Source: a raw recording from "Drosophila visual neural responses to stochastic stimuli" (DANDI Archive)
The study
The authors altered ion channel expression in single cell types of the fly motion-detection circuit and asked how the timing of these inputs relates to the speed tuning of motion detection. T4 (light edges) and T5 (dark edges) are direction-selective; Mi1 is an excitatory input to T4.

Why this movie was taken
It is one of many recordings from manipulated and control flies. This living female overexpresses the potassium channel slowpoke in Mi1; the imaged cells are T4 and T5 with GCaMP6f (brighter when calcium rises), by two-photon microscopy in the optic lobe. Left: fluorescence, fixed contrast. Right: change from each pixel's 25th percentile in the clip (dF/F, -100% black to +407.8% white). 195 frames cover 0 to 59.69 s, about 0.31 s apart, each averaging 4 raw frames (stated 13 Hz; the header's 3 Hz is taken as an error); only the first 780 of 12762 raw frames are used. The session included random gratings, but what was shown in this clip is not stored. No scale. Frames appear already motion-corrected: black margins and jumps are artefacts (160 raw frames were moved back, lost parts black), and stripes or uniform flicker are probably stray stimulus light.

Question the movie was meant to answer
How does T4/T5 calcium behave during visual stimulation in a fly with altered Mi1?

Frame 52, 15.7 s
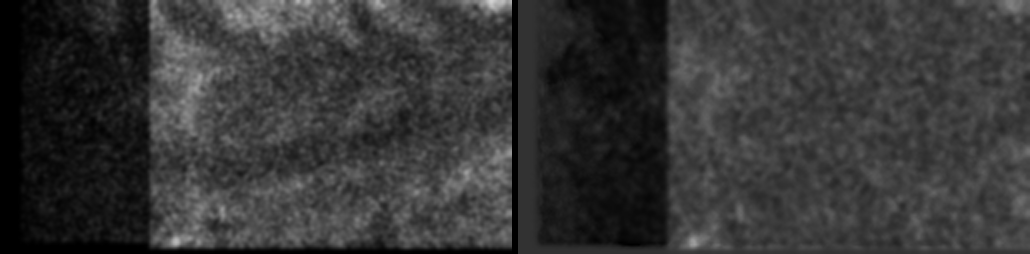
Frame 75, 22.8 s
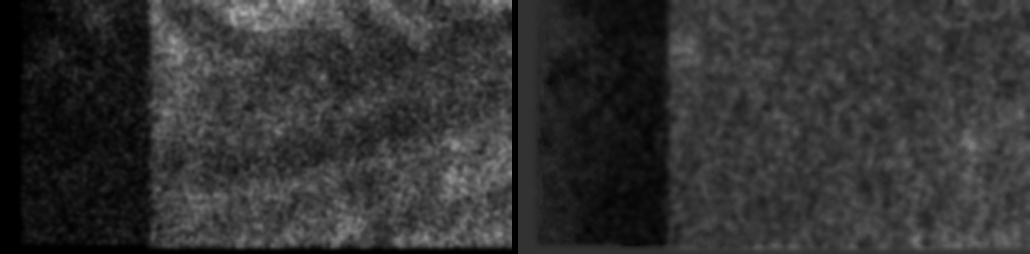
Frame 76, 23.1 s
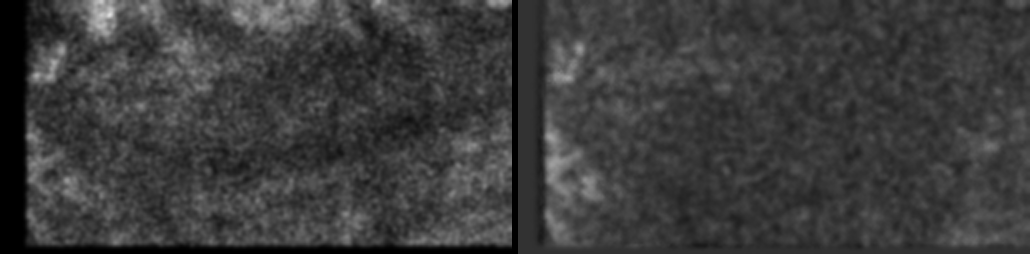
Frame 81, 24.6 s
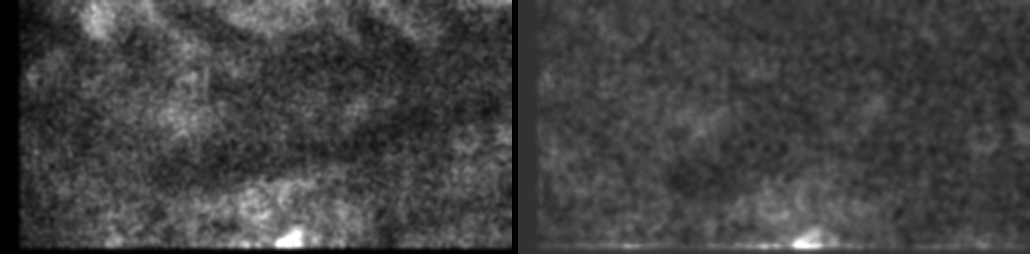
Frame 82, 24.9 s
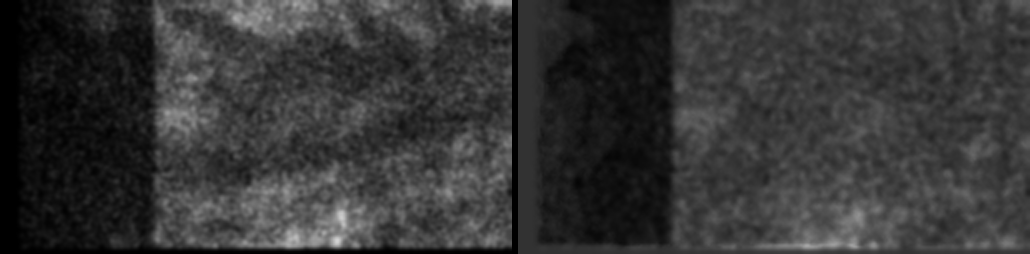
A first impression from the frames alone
Stationary activity appears after the first and third sequences but not after the second and fourth. Seen in frames and notes: after the first sequence an upper patch stays raised and the lower cluster region is active at 17-20 s, on a shared lift. After the third sequence the lower cluster stays raised from 35.4 to about 43 s and an upper patch is seen from about 39 to 44 s. After the second and fourth, both regions become quiet (30.5 s, 52-57 s). The cluster region rises again with a shared lift at 58-60 s. Inference: some terminals may track a steady visual state, perhaps screen brightness, as well as motion. Stray light alone should not make compact groups. Whether this depends on Mi1 or on slowpoke is unknown.

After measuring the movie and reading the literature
Two patches glow longer after alternate visual events
In one fly's motion-detecting cells, two small patches stayed active for several seconds after the first and third of four visual events, but their slow rise and fall did not follow the apparent screen brightness, and of five other flies only one, a control without the genetic change, clearly repeated such a pattern.

The reader noticed that two stationary patches stay bright after the first and third waves of activity but not after the second and fourth. At those sites, in this fly, this is real, on 2 of 2 occasions. The upper patch exceeds its surroundings by 295 and 267 units after sequences one and three, by 65-77 in quiet windows; the lower cluster by 167 and 351 against 64-76. Because those regions were drawn on the effect, I picked sites in one interval and tested them in the other with separate baselines: the maps agree at r=0.68, 4 of 5 and 3 of 4 maxima repeat, and none is raised in the remaining quiet window. Lateral shift is about a pixel.

The brightness reading is weaker. No stimulus record exists and the source paper could not be opened, so the decisive test could not be run. A field-wide lift nearly independent of tissue brightness looks like added light, similar alternation appears in four of five other flies, weakly in one, and local activity is time-locked across all six. The likely stimulus is alternating light and dark edges, which a paper from the same laboratory uses to separate T4 from T5. That is inference. But the upper patch builds over seconds and falls while the lift changes far less, and its correlation with the lift within plateaus is 0.02 and -0.14; the cluster's is 0.18 and 0.45. The cluster is twice as strong on the second occasion, and a lower-right spot is active after sequence two.

Nor is it general. Among five other flies, only control 835 passes the held-out test. Slowpoke fly 796 and controls 313 and 034 do not; 946 passes numerically through top-edge artefact. One of three slowpoke and one of three control flies thus show it, giving no support to an effect of slowpoke. Some bumps share timing between flies, so something else may have been shown in these intervals.

Averaging four raw frames cannot create patches lasting seconds, but axial motion cannot be excluded, and 60 s allows only two repeats.

The nearest paper opened shows T4 terminals responding to full-field light onset, and Mi1, a major T4 input, holding a plateau in light. What might be new is slow ramps at isolated sites; with two repeats in two of six flies this cannot be claimed. Verdict: localized repeat confirmed here, brightness coding only partly supported, low interest until aligned to the stimulus over the whole session.

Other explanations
1. Other, unrecorded stimulus content (slow or local motion, slow completion of an edge); about 0.3. For: 835, 313 and 796 also show local activity at about 20-24 and 36-43 s. Against: the main-movie patches stay in place for many seconds, and 034 and 946 are nearly flat then.
2. Spontaneous or state-dependent calcium that fell on both lifted intervals; about 0.15. For: bumpy course, variable amplitude, two repeats, 4 of 6 flies without it, and activity at other sites in quiet intervals. Against: the same sites both times, held out, in 2 flies.
3. Stray light, z motion, registration or display processing alone; about 0.05. For: the lift is additive, 160 raw frames were shifted, axial motion cannot be measured, and edge artefacts did produce a false repeat in 946. Against: patches rise by about 90-290 units over their local ring where the lift is about 40; lateral shifts are small.
4. Slow decay of an edge response or of the indicator: disfavoured, as the upper patch rises for several seconds after the edge.
5. An effect of slowpoke in Mi1: unsupported; 1 of 3 slowpoke and 1 of 3 control flies show it.

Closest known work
Nearest: PMC13211874 (opened, passages): T4/T5 terminals with GCaMP6f under 5 s full-field ON/OFF flashes. Control T4 responds at light onset, with a fitted decay; Mi1 shows a transient then sustained ON plateau; blocking C2 or C3 enhances T4 flash responses. Same: non-motion light responses in T4/T5 terminals and a plausible sustained input. Differs, and left as possibly new: slow ramps lasting seconds at isolated sites. It has a known stimulus, population averages and no slowpoke.
PMC8371135 (opened, passages): T5 and inputs to static bars and flashes; Tm9 is sustained to OFF. Differs: OFF pathway.
PMC10522332 (opened, passages): T4/T5 ROIs sorted by light against dark edges; filters against stimulus-light leak. Supports the probe reading; its filters argue mildly against stray light. Differs: drifting gratings.
PMC8967382 (not opened; abstract): lamina neurons carry luminance and contrast to the ON pathway. Differs: upstream cells.

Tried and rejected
The first difference map was discarded: a parallel script had overwritten its input; redone in checks. A check failed on syntax; rerun as a check. Hand-drawn ROI statistics and maps sharing a quiet window (r=0.74) are circular or inflated, so a check replaced them as the test. Per-pixel z thresholds were not used as significance: the dark-against-dark null also passed many pixels. 034's negative regions looked like light suppression but mostly reflect a burst at 28-31 s. 946's significant map correlation was rejected as edge artefact. Flat brightness coding was tested and not supported. Between-movie correlation of the 10th percentile was spoiled by black margins in 313 and 796.
Processing: averaging 4 raw frames cannot create a patch lasting seconds, but hides fast flicker; the 25th-percentile baseline does not affect the left-panel values used here; inverting 8-bit gamma display gives approximate units; a 60 s excerpt leaves only two repeats.

